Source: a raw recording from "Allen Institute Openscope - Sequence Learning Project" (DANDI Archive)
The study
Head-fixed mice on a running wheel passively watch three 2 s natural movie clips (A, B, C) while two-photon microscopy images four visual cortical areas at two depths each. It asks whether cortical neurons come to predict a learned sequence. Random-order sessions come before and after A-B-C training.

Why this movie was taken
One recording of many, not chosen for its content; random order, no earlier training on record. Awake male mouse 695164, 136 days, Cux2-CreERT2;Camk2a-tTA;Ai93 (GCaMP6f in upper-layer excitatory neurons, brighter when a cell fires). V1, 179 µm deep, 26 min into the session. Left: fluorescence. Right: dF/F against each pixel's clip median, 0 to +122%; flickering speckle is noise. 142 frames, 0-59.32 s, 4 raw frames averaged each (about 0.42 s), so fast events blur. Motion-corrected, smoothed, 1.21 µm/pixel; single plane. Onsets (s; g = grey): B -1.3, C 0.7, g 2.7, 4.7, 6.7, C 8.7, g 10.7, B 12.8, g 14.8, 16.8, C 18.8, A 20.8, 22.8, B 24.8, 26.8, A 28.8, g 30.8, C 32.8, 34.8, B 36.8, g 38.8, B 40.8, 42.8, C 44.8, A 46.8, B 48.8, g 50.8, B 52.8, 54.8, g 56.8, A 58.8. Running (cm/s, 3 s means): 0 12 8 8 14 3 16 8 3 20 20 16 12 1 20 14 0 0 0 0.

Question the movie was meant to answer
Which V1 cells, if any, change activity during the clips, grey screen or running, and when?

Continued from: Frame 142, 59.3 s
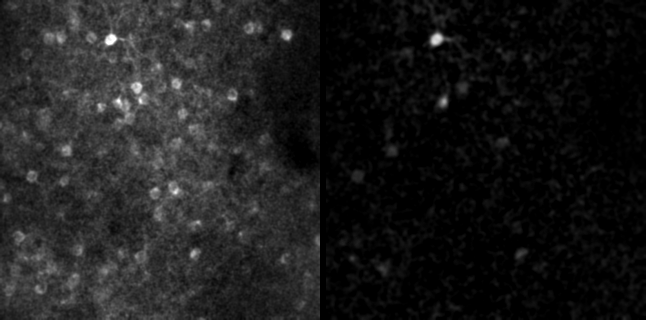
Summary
Upper-layer pyramidal neurons in V1 combine visual, recurrent and running-related inputs, and inhibition probably keeps their firing sparse. Throughout this movie, small, changing sets of cells fired, usually for under two seconds, with no coordinated wave. Grey did not silence the plane: staggered bursts appeared from 2.9 to 8.8 s, and a lower-field neuron lit its soma and long dendrites at 15.6 s and again at 57.6–58.1 s. One left-edge neuron burst repeatedly under grey, A and C.

Clip C instead drew out a repeated order: a cell beside the dark gap and a dendritic arbor early, a mid-left neuron about 1.0 s in, and an upper-field neuron at about 1.4 s. Back-to-back A (20.8, 22.8 s) and B (24.8, 26.8 s) recruited mostly different cells. The arbor lit most extensively late in A at 30.7 s, then went nearly dark by 31.6 s. With the mouse still from about 48 s, bursts continued under grey (57.6–58.5 s). Dendritic signals usually vanished before somatic ones, consistent with faster calcium clearance from thin branches, although weaker dendritic signals also reach the noise sooner.

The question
Largely answered for C. The cell beside the gap reached +65 to +109% in five of six C showings, 0.6–1.0 s after onset (peaks 1.7, 9.7, 19.4, 33.7, 45.4 s), only +20% in the immediate repeat (35.3 s), and never above about +26% outside C. A mid-left neuron fired 1.0 s into four C showings (1.7, 9.7, 19.8, 33.7 s). An upper-field neuron fired about 1.4 s into five, including the repeat (10.1, 20.2, 34.1, 36.2, 46.3 s), but also late in some B clips. Population patterns correlated on average 0.41 between C showings and about 0 between C and other stimuli. Such brief, precisely timed episodes are typical of mouse V1 movie responses (PMC8397750).

For B, an upper-left neuron was strong in five of ten showings and never outside B apart from fading signal, so B locking is weaker. A has no convincing candidate. No cell reliably followed grey onset: lower-field bursts came after some B clips but not others. Running did not set activity: near-silence occurred at 20 cm/s (31.6 s), and strong bursts at 0 cm/s (58.5 s). Its 3 s averages cannot exclude effects on individual cells. Few repeats and one plane limit confidence. A deeper plane of this mouse in the same session showed clearer locking to A than to C, so the preference for C may be local.

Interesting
1. In the immediate repeat of C the gap cell, mid-left neuron and arbor were weak or silent, yet the upper-field neuron still fired. This could be adaptation acting on some cells only, but there was one such repeat, so confidence is low. Trace these cells across the session, comparing C after C with C after A, B or grey, matched for running.

2. The central arbor lit early in five C showings, with little sign of a depth shift, but most strongly outside C at 30.7 s, when dendrites nearly matched the soma in brightness. Dendritic calcium spikes could contribute, but a soma partly out of plane or overlapping neighbours could mimic this. The signal is clear; its mechanism is uncertain. Fast multi-plane imaging of soma and dendrites, or sparse labelling with a somatic patch recording, would separate these.

3. The plane sometimes fell almost silent, during fast running (31.6 s) and stillness (50.9 s). This may reflect shared inhibition or internal state, or simply chance in a sparse population. The quiet is moderately clear, its cause unknown. Compare population counts with shuffled traces, and record pupil size and interneuron activity alongside.

